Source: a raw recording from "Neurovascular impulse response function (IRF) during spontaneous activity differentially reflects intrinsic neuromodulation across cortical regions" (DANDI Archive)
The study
The authors image the dorsal cortex of awake, head-fixed mice during spontaneous activity and ask whether the coupling between neuronal activity and haemodynamics depends on neuromodulation. Pupil, whisking and body movement track arousal.

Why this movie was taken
It is one of many resting-state recordings, not chosen for its content, so it may be uneventful. Female Thy1-jRGECO1a mouse Thy1_332, with EEG electrodes; windows over both hemispheres, anterior up (may be rotated or mirrored). Left: population neuronal calcium (jRGECO1a). Middle: norepinephrine (GRAB-NE). Right: total haemoglobin (blood volume; dilating vessels brighten). All show the same field as change from each pixel's clip median, so constant differences are removed; black is outside the exposed cortex. Black to white: calcium -6.0 to +10.1% dF/F, GRAB -3.5 to +3.3% dF/F, haemoglobin -2.1 to +3.9 uM. 181 frames over 54 s, 0.3 s apart; every second middle and right frame is interpolated. Smoothed; single cells are not resolved. Fluorescence is corrected for haemoglobin absorption, but vessel artefacts can remain; motion and bleaching are uncorrected. No spatial scale. No stimulus. Pupil (% of eye diameter): about 50 at the start, 36-42 from 20 to 38 s, then rising to 64 by 48 s; body movement peaks at 46-48 s.

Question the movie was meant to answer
How do calcium, norepinephrine and blood volume vary over time and across cortex at rest, and how do they relate to each other and to arousal?

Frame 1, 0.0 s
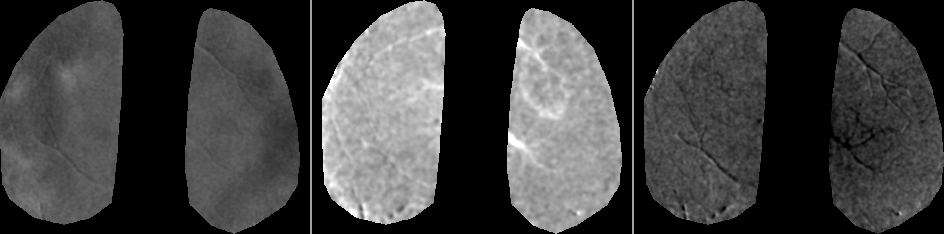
The system is awake dorsal cortex, where excitatory neurons expressing jRGECO1a, noradrenergic axons from the locus coeruleus and the pial and parenchymal vessels share the same tissue. Population calcium reports pooled spiking and neuropil activity, and GRAB-NE reports extracellular norepinephrine. Total haemoglobin follows blood volume, set largely by arteriolar smooth muscle. From other work, local activity dilates arterioles within a second or two, whereas norepinephrine rises with arousal and can constrict them through adrenergic receptors. The recording asks how these two influences combine as arousal drifts without a stimulus.

At the start the mouse is at intermediate arousal, with the pupil near 50%. Cortical neurons are quiet: calcium lies near or slightly below its clip median, with only weak patches of higher activity in one hemisphere. Norepinephrine sits modestly above its median across both hemispheres, while blood volume is below its median, most clearly in branching surface vessels of the other hemisphere, which probably are relatively constricted. That combination fits noradrenergic tone holding vessels narrow, but one frame cannot show cause, and low neuronal drive would also suffice. The streaks of high GRAB-NE follow those same vessels, so they are probably residual haemoglobin artefact rather than local release.

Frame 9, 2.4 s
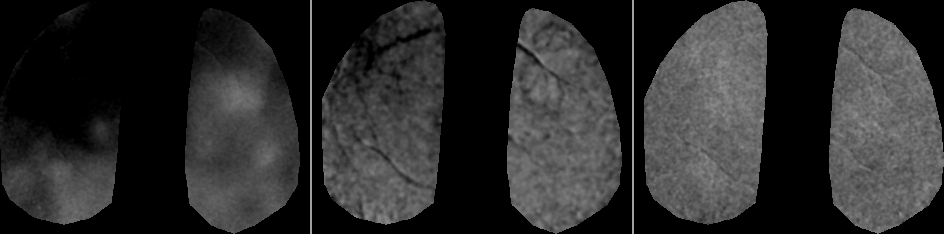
Cortical neurons fire in brief, shifting bouts rather than at a steady level. In one hemisphere calcium rises anterolaterally by 0.9 s, peaks in lateral cortex at 1.2 s and is strongest medially at 1.5 s, so activity shifts between areas or sweeps across them. By 2.4 s calcium in the front of that hemisphere has plunged below the display range, while the other hemisphere holds active patches. A synchronous pause in firing could contribute, but most of the fall takes only 0.3 s, fast for jRGECO1a (half-decay about 0.39 s in mouse visual cortex, PMC4846379), so motion or an optical change may exaggerate it.

GRAB-NE swings too quickly to follow arousal alone: it falls below its median by 0.6 s, returns to about 1% above it across both hemispheres at 1.8 s, then drops to its lowest level so far at 2.4 s, most in that same anterior region, which suggests a shared artefact. Blood volume moves the opposite way at the end, rising across both hemispheres between 1.8 and 2.4 s; this fits delayed dilation after neuronal activity, but a common optical or pulsatile disturbance would also oppose the two signals. The early vessel contrast reversed within about a second, so it was more likely motion or pulsation than the sustained constriction I suggested.

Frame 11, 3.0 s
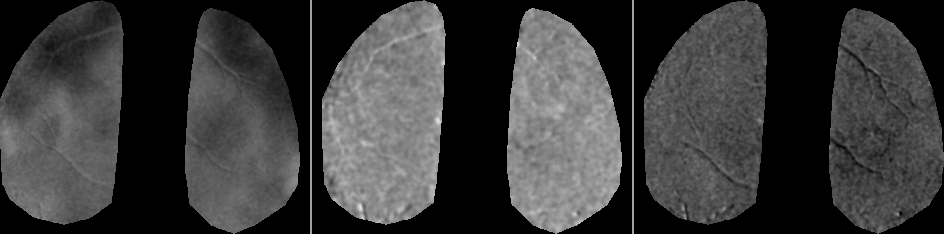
Cortical neurons come out of the anterior trough quickly. Calcium in the front of the affected hemisphere climbs from below the display range, patchily at first, with medial and lateral areas ahead of the territory between them, and by 3.0 s most of it is near the clip median. The focal active patches in the other hemisphere fade, leaving both hemispheres more uniform, with the frontal areas still lowest. A brief, local pause in firing followed by resumed drive could explain this, and recovery staggered between areas argues against a purely optical shift.

Norepinephrine rises above its median across both hemispheres while blood volume falls below its own, with opposite contrast along the same surface vessels. This could resemble noradrenergic constriction, but 0.6 s is very short for a cortex-wide vascular response, so aliased pulsation, motion or imperfect haemoglobin correction is likelier. The quick reversal also weakens my earlier reading of the blood-volume rise as delayed dilation.

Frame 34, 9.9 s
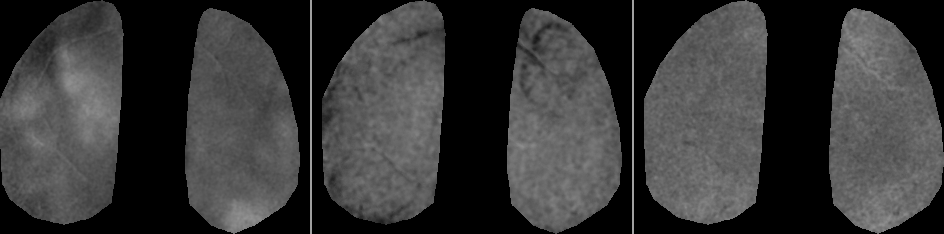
Cortical neurons alternate between regional bouts and broad lulls, with excitation often shared across hemispheres. By 7.5 s calcium is high in frontal and lateral cortex of both hemispheres, while central areas stay low. By 8.7 s it is low across most cortex; activity then returns patchily, strongest in a medial territory of one hemisphere by 9.9 s. Callosal connections or common thalamic input could provide the shared drive.

Vessels may follow the bout: at 8.7 s blood volume is relatively higher in much of the frontal and lateral cortex and lower centrally, echoing the calcium pattern 1.2 s earlier. This fits delayed arteriolar dilation better than the earlier rapid swings did, though one cycle is weak evidence.

GRAB-NE and blood volume also move inversely: at 5.4 s norepinephrine signal is high as blood volume plunges, and both reverse by 6.6 s. Noradrenergic constriction is possible, but the signal's branching vessel pattern points to substantial haemoglobin contamination. The diffuse component could still include real release.

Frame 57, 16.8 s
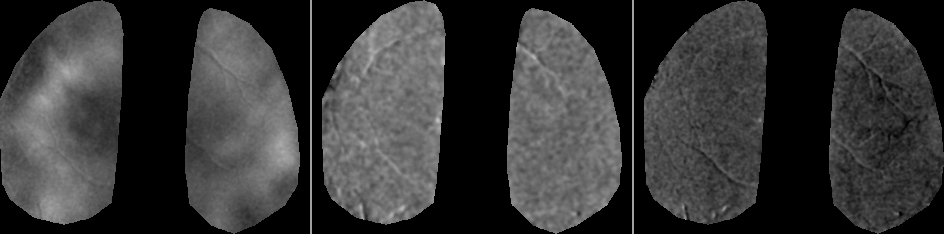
Cortical neurons keep alternating between lulls and bouts, and the bouts now take a more spatially organised form. Calcium in the medial territory loses its lead by 11.1 s, and scattered patches follow. At 14.4 s one hemisphere is largely quiet while the other keeps focal activity. Both rise broadly by 15.6 s, then one hemisphere leads a strong lateral bout at 16.5 s, and by 16.8 s activity favours lateral cortex on each side over more medial cortex. This roughly mirrored pattern supports shared callosal or thalamic drive, although the hemispheres clearly can diverge.

Blood volume is slightly raised at 15.6-16.2 s, during and just after the broad calcium rise, and low across both hemispheres at 16.8 s. Cortex-wide swings of this size recur every second or two, so the low value at 16.8 s does not show that local dilation failed. GRAB-NE and blood volume mostly oppose each other, as from 9.9 to 11.1 s and again around 12.0 and 13.8 s, although both rise from 12.6 to 13.2 s, so the GRAB-NE signal is not simply inverted haemoglobin. Real noradrenergic fluctuation remains plausible, but paired light and dark vessel edges after 14.4 s suggest slight brain displacement.

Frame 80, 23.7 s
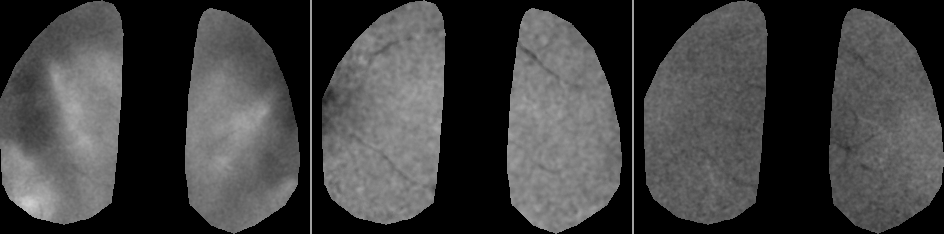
Cortical neurons fire in area-specific bouts that are often shared by matching territories, and local blood volume follows them about a second later. After the lateral bout, the 17.4 s fall in blood volume spares lateral cortex in one hemisphere and is deepest medially. Calcium leaves the lateral belt by 18.0 s for central cortex, most in one hemisphere, where winding surface vessels, probably pial arteries, visibly fill at 18.6 s. Calcium then flares anterolaterally on both sides at 20.4-20.7 s and drops into a broad lull by 21.3 s; blood volume stays higher over that anterolateral area at 21.0-21.6 s, by about 0.5 uM in one hemisphere. Lateral cortex of both hemispheres is active at 22.2 s, and by 23.1-23.7 s medial bands are active on both sides. These repeats favour neurovascular coupling at roughly one second.

The pupil narrows to 36-37% after 20 s, so this is a lower-arousal state, in which other work finds more synchronous, slow cortical activity.

GRAB-NE shows its largest rise so far at 17.4 s, about 1.8% across both hemispheres, as blood volume reaches a trough, and both reverse by 18.6 s. The pupil stays near 40%, and vessels carry the brightest traces, so absorption or motion probably contributes, though a brief release is possible. GRAB-NE then fluctuates without a clear sustained fall despite the smaller pupil. It dims over frontal cortex after the anterolateral bout, where local blood volume is raised.

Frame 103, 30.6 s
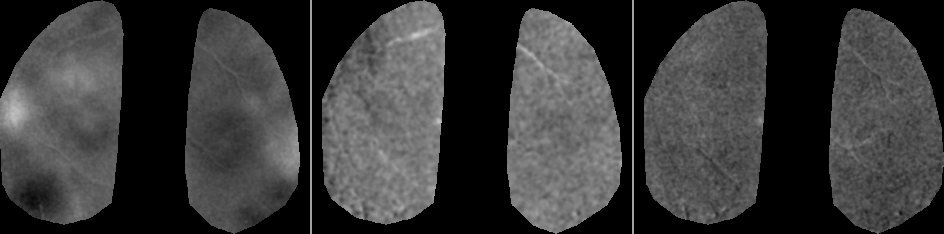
At low arousal, cortical neurons still fire in local bouts that move between areas. A lateral territory is quiet at 23.7 s, strongly active at 24.9 s for about half a second, low again at 27.0-28.2 s and active once more at 30.6 s, with a weaker counterpart in the other hemisphere at 24.9 s. Between them, medial and central cortex of both hemispheres is active together at 29.1 s. In the more affected hemisphere, posterolateral cortex is active 1.2 s before each of these lateral bouts, then falls, deeply by 30.6 s. This could reflect a recurring corticocortical sequence or a travelling slow wave, but two examples at this sampling cannot establish propagation. Shared thalamic or callosal input may align the hemispheres, although they diverge at 28.2 s.

Vessels answer the medial bouts more clearly than the lateral one. Blood volume rises over the recently active bands at 24.0-24.6 s and over central cortex at 30.0 s, most in one hemisphere, each about a second after medial activity. After the 24.9 s lateral bout, the more active territory ends up only about 0.2 uM above its surroundings by 26.4 s, and the weaker side shows no local rise, so a very brief bout may recruit little dilation.

GRAB-NE shows no sustained decline with the small pupil. From 28.2 to 29.4 s it rises as blood volume falls, but the reversing vessel contrast favours haemoglobin artefact or motion over rapid noradrenergic constriction.

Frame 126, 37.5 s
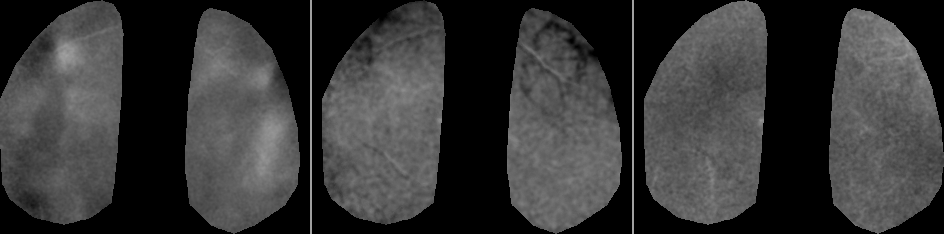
At low arousal, cortical neurons keep switching between bilateral bouts and lulls. Activity at 31.8 s forms patches farther medial and frontal in one hemisphere and an elongated lateral band in the other, then at 32.1 s lateral cortex of both hemispheres flares while medial cortex plunges, a strong mirrored contrast that is gone by 32.4 s. Cortex is mostly quiet at 33.0-34.2 s, then anterolateral areas activate on both sides from 35.1 s, peak in one hemisphere at 35.4 s and stay active for about a second while the rest of cortex is low. Posterolateral cortex brightens at 33.0 and 36.3 s without a strong lateral bout following in that hemisphere, which weakens the recurring sequence I proposed.

The anterolateral bout again precedes relatively high frontal and anterolateral blood volume at 36.0-36.6 s, 0.7-1.0 uM above the rest of each hemisphere, despite low volume centrally. After the briefer lateral flare, lateral blood volume is also relatively higher, by about 0.3 uM at 32.4-33.0 s, although part of that difference was already present and the cortex as a whole is low. With the similar episodes near 18 and 21 s, this supports local dilation at about one second, small enough to be hidden by cortex-wide swings.

GRAB-NE peaks separately at 33.0, 34.2 and 36.0 s, dipping below its median between, while the pupil is small. Bright vessel branches with low blood volume, then dark frontal vessels at 37.5 s, suggest residual haemoglobin absorption. However, GRAB-NE falls at 34.8-35.4 s while blood volume stays low, so some norepinephrine fluctuation remains possible.

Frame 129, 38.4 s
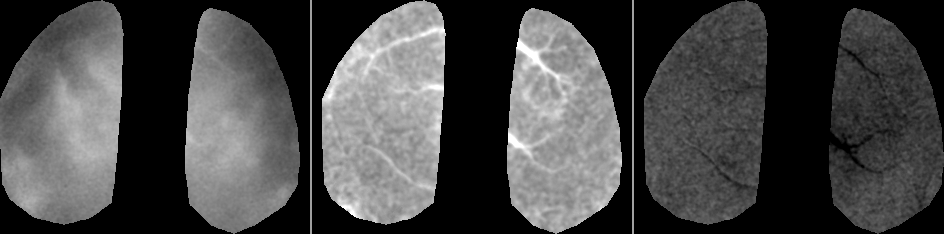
Cortical neurons move from local bouts into a broad, shared activation, just as the pupil's narrow period ends. The focal anterolateral and lateral patches fade by 37.8 s, as frontal cortex turns quiet. Calcium dips patchily at 38.1 s, then by 38.4 s is raised across medial and central cortex of both hemispheres. Common thalamic or neuromodulatory drive, perhaps an early arousal, could explain this symmetry.

GRAB-NE rises across the whole exposed cortex by 38.4 s while blood volume falls. The diffuse rise away from vessels makes a locus coeruleus burst plausible. However, the brightest GRAB-NE traces match vessels losing haemoglobin signal, so part is probably incomplete absorption correction. The 38.1 s values are probably interpolated, so the order of these two changes is unresolved.

These vessels thicken toward the midline, so several are probably veins draining to the sagittal sinus. Their darkening may reflect venous emptying or a pressure change rather than arteriolar constriction, which qualifies my first note.

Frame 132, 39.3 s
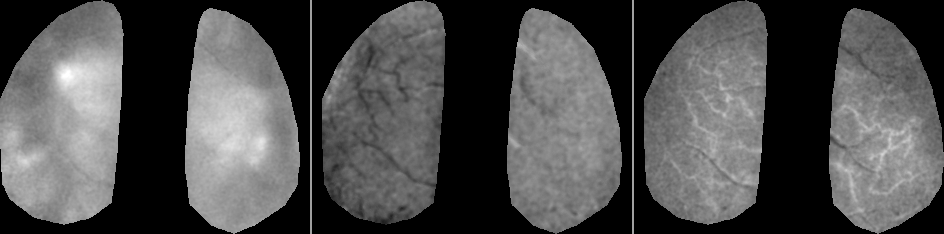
Cortical neurons intensify the shared activation into a brief, strong bout, and arteries then appear to dilate over the active territory. Calcium peaks at 38.7 s, above the display range in medial frontal-to-central cortex of one hemisphere and in a smaller central-lateral focus of the other. By 39.3 s these maxima have shrunk, but calcium is still about 4% above its median on average in both hemispheres, so the activation has widened and flattened rather than ended. The pupil widens over these seconds, which fits an arousal-related drive.

By 39.3 s, thin, winding vessels gain haemoglobin signal in both hemispheres, mostly over or near these active areas, while the straighter vessels thickening toward the midline stay dark. They are probably pial arteries widening upstream of veins that have not yet filled. This is the strongest evidence so far for local neurovascular coupling, with a delay of roughly 0.5-1 s (the 39.3 s vascular values are probably interpolated).

GRAB-NE falls mainly in one hemisphere, partly as dark vessel traces, so haemoglobin absorption probably contributes. The fast, lopsided reversal weakens the locus coeruleus burst I proposed at 38.4 s.

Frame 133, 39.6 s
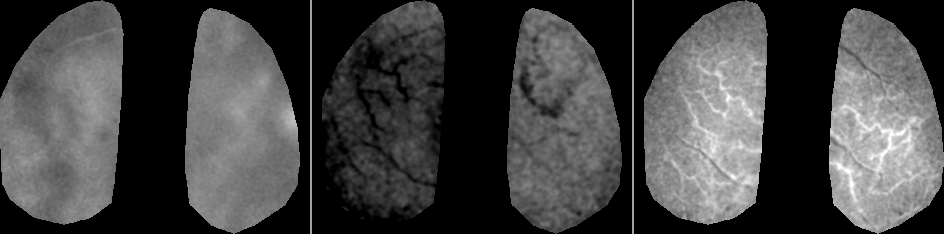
Pial arteries keep dilating as the neuronal bout subsides, so the vessels lag the activity that recruited them. By 39.6 s calcium has fallen from about 4% to 1.5-2% above its median, without the strong medial maxima and with one focus left at the lateral edge of one hemisphere. The winding arterial branches gain haemoglobin signal along their whole length, and the tissue between them rises above its median, while medial vein segments stay dark. This order fits arteriolar dilation spreading through connected branches, with capillary filling before venous drainage. The 39.3 s vascular values are probably interpolated, so most of the filling falls between 39.0 and 39.6 s, within about a second of the calcium peak.

GRAB-NE falls further in both hemispheres, to about -2.3% in one and -1.0% in the other, although blood volume rises equally in both. The steeper hemisphere already lost about 1.5% of GRAB-NE signal per uM of added haemoglobin before this bout, against about 0.5% in the other, and those same ratios largely predict both falls. Unequal residual absorption is therefore the simplest account, including the dark traces on dilating arteries in the steeper hemisphere; a lopsided fall in norepinephrine is not needed.

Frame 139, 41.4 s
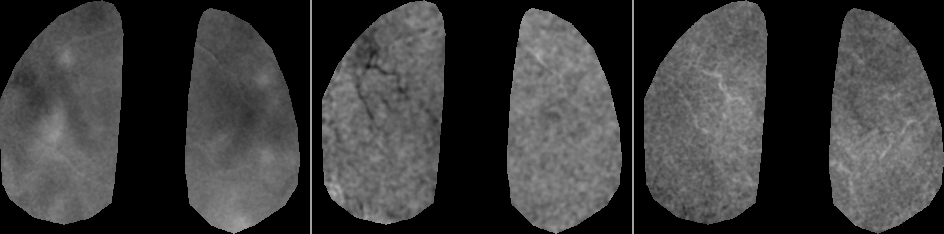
Pial arteries hold their dilation briefly, then relax, so the blood-volume response to the 38.7 s bout is a pulse lasting about two seconds. The winding branches stay full through 40.2 s, then lose haemoglobin signal from 40.5 s, leaving faint traces by 41.4 s as the tissue between them falls too. Dark vein segments fade without clearly brightening, so I see little evidence for the later venous filling I expected.

Cortical neurons return to small, shifting bouts, including roughly mirrored medial foci at 40.2-40.5 s, probably through shared callosal or thalamic drive. By 41.4 s calcium is low over much of the cortex. These weaker bouts produce no clear second arterial response.

GRAB-NE recovers as blood volume falls, and dark traces persist on arteries that still hold extra blood, favouring incomplete absorption correction. Its recovery, like the lopsided trough, follows blood volume and brings no sustained norepinephrine rise above median that would clearly explain arterial narrowing. Fading vasodilator drive is a simpler account.

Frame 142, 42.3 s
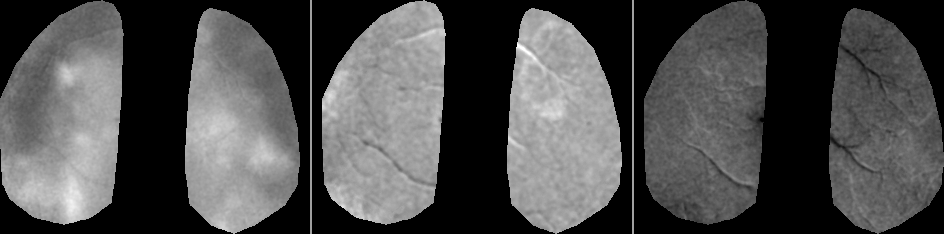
Cortical neurons leave a lull and enter a shared activation of medial and posterior cortex, probably driven by common thalamic or callosal input as the pupil keeps widening, from about 38% before the previous bout to about 51% now. Calcium sinks further at 41.7 s, leaving a few focal patches. It returns near its median at 42.0 s, then rises strongly by 42.3 s over roughly matching medial and posterior territories, while frontal and lateral cortex stay low.

GRAB-NE is already raised across both hemispheres at 42.0 s, before this bout, so the bout cannot have caused that rise. Its spread between vessels makes noradrenergic release with rising arousal plausible, although blood volume falls simultaneously and absorption may contribute. This reopens noradrenergic constriction, which I discounted at 41.4 s, as a possible aid to the continuing vascular fall.

Large veins show paired light and dark edges, opposite in sign between hemispheres, and traces even in calcium, so the brain probably shifts slightly. The bout is too recent to judge dilation.

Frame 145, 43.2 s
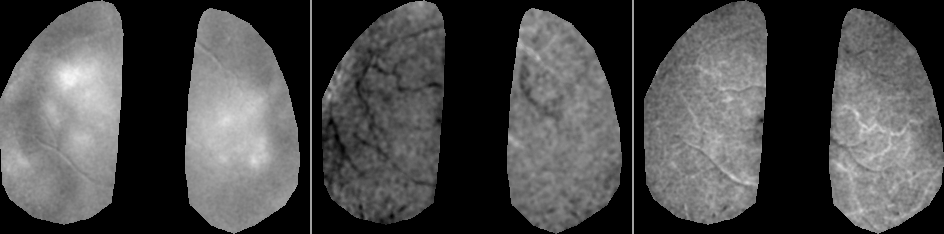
Pial arteries dilate as the medial bout peaks, repeating the sequence seen after the 38.7 s bout and strengthening the case for local neurovascular coupling. Calcium intensifies along a medial band of one hemisphere at 42.6 s, then is strongest anteromedially there and over central cortex of the other at 42.9 s. By 43.2 s these maxima have eased, but most of the cortex remains more than 2% above its median, so neurons stay broadly active. Winding arteries fill between 42.6 and 43.2 s (the 42.9 s vascular values are probably interpolated), within about a second of bout onset. Blood volume rises most over central and posterior cortex, while the quieter front of one hemisphere stays lower and its medial veins remain dark.

GRAB-NE falls after 42.6 s, again much more in one hemisphere, along traces that partly match filling arteries. The same lopsided pattern, now while the pupil widens, favours haemoglobin absorption over a real norepinephrine decline; strongly filled arteries opposite again lack clear traces, as expected if absorption is better corrected there. The renewed dilation weakens the noradrenergic constriction I reopened at 42.3 s.

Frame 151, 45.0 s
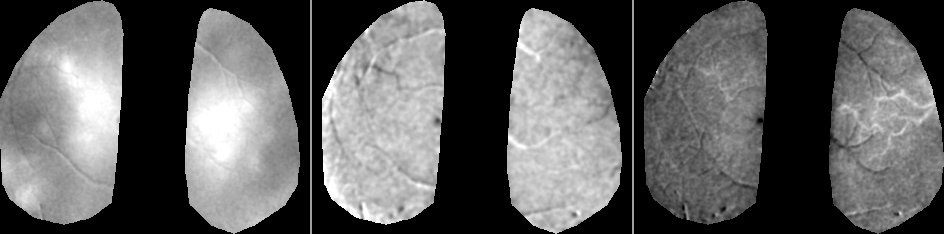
As arousal climbs, cortical neurons no longer fall back between bouts but hold a sustained, cortex-wide activation whose strongest territory keeps moving, probably through common thalamic or neuromodulatory drive. Calcium spreads medially at 43.5 s and into frontal and anterolateral cortex of both hemispheres at 43.8-44.1 s. It dips at 44.4 s only to about 4% above its median, then surges over medial and central cortex on both sides by 45.0 s.

GRAB-NE stays low through 43.8 s, then rises across both hemispheres by 44.4 s and further by 45.0 s, ahead of the strong surge. Its spread between vessels, with the pupil widening, makes locus coeruleus release plausible, and rapid pupil dilation accompanies noradrenergic axon activity in other work (PMC5105162). The rise also exceeds what the simultaneous fall in blood volume would predict from earlier, quieter swings. However, GRAB-NE brightens along emptying veins and stays dark on some filled arteries, so absorption contributes.

Blood volume peaks near 43.8 s, then drops in tissue and veins, while winding arteries empty only partly and remain visibly full over central cortex, especially in one hemisphere. Any noradrenergic constriction therefore does not abolish local dilation; venous or capillary emptying could explain much of the wider fall. The new surge is too recent to have caused this dilation.

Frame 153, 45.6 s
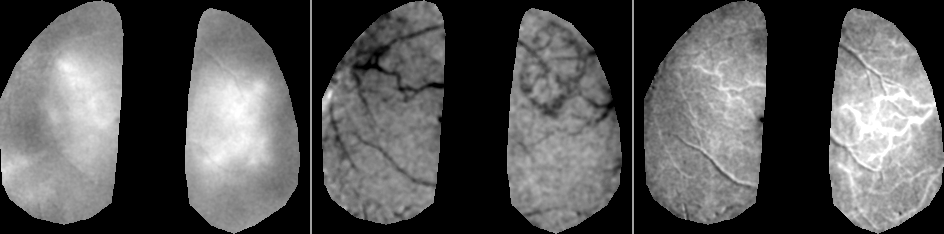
Pial arteries dilate strongly in the wake of the shared neuronal surge, the third arterial filling since 38 s to follow a rise in activity. By 45.6 s winding arteries have widened in both hemispheres, most over central cortex of one, where calcium had been among the strongest. These branches were already partly full, so new dilation adds to the old. Blood volume also rises in tissue beyond the strongest activity, which suggests conducted dilation or a global change as arousal climbs. Neurons ease only slightly: calcium is still 4-5% above its median on average, raised medially and centrally but less focal than at 45.0 s, while a lateral area in one hemisphere remains quieter.

GRAB-NE drops across both hemispheres. Its darkest traces in one match filling arteries, implicating absorption, yet the fullest arteries opposite mostly lack traces, while an anterior loop darkens, so correction is probably uneven. Such a rapid reversal while the pupil widens weakens the norepinephrine release I suggested at 45.0 s, although the fall is smaller than the large rise in blood volume would predict. Paired vein edges fit slight brain shift.

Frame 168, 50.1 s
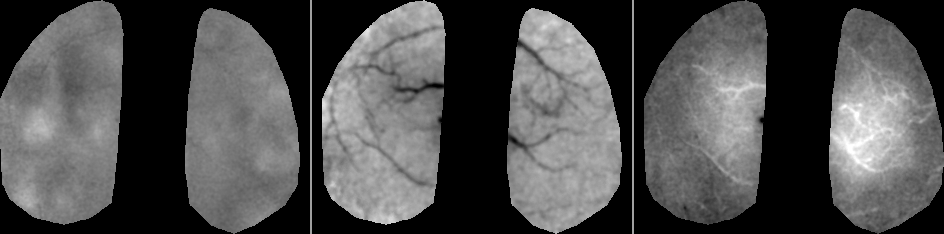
Cortical neurons reach one of their strongest shared activations as the mouse moves: calcium exceeds the display range over medial and central cortex of both hemispheres at 46.2 s and stays near 5% above its median until about 48 s. It then declines steadily and, by 50.1 s, averages about 2% above median with a few foci, chiefly one lateral patch. The pupil meanwhile reaches and holds 64%.

Arteries stay widely dilated through about 48 s. Blood volume then falls frontally and laterally but persists over the recently active medial and central cortex. By 50.1 s straighter vessels thickening toward the midline hold extra blood, probably the venous filling I looked for at 41.4 s.

GRAB-NE climbs from its trough at 46.8 s to a peak at 49.2 s, after the movement and pupil rise, then eases. Because it rises even where tissue blood volume remains high, and by far more than the small drop in blood volume predicts, real norepinephrine release is now more convincing, although vessel traces show continued absorption and movement itself can disturb the sensor signal. Noradrenergic constriction could help narrow the surround while local activity keeps the centre dilated, but falling neuronal drive could also explain this.

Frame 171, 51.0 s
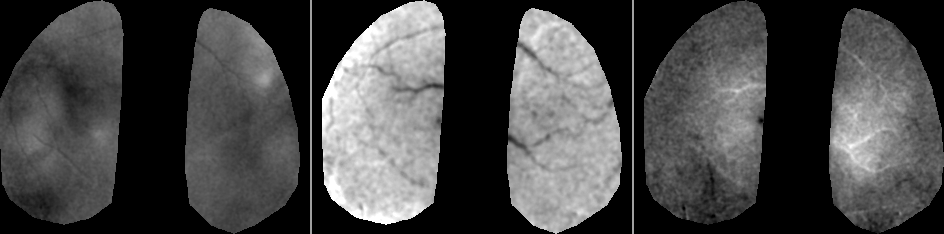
Cortical neurons sink into a widespread lull after the movement-related surge, although the pupil is still wide at 64%, so cortical activity tracks the end of movement more closely than pupil-indexed arousal. Calcium falls below its median over most cortex, interrupted by roughly mirrored medial foci at 50.4 s and one anterolateral focus at 51.0 s, so brief local firing continues. Vessels lose the dilation the surge left behind: blood volume drops in lateral and posterior tissue, and the winding arteries over central cortex narrow. Vessel segments joining the midline stay fuller, consistent with venous blood clearing last.

GRAB-NE dips slightly at 50.4 s, then climbs strongly by 51.0 s, exceeding the display range along one hemisphere's lateral and posterior margins, so the easing I noted at 50.1 s was brief. With the pupil still wide, sustained locus coeruleus release could be helping constrict vessels. However, GRAB-NE is brightest where blood volume is lowest, and its vessel traces fade as those vessels empty, so absorption probably shapes this gradient. Fading neuronal drive could also explain the vascular fall.

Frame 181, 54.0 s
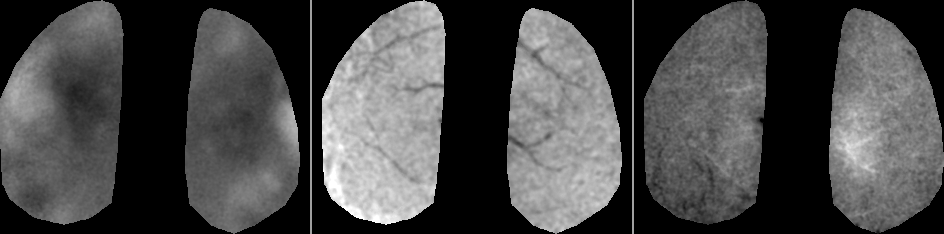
Cortical neurons move from the lull into lateral bouts, while medial cortex stays quiet and the pupil remains wide. Calcium sinks further by 51.9 s, deepest in frontal-central cortex of one hemisphere. At 52.5 s an anterolateral focus flares in the opposite hemisphere, with a weaker frontal partner. The first hemisphere's lateral belt is then strongly active by 53.1 s and peaks anterolaterally at 53.4 s, with weaker lateral activity opposite. Both fade by 54.0 s. Shared callosal or thalamic input could link these unequal bouts.

Blood volume rises diffusely between 52.2 and 52.8 s, over quiet medial cortex as well as active areas, so local firing does not readily explain it; vasomotion or systemic pressure might. It falls again by 53.4 s. Lateral tissue over the active belt shows no clear dilation by 54.0 s, though the recording ends too soon to judge that response. One medial territory keeps about 2 uM of extra blood throughout, despite low calcium and after its arteries have narrowed.

GRAB-NE declines from 51.6 to 53.4 s, then partly recovers by 54.0 s. This weakens the sustained release I suggested at 51.0 s, though real noradrenergic fluctuation beneath residual absorption remains possible. It no longer simply opposes blood volume, since both rise slightly at the end.

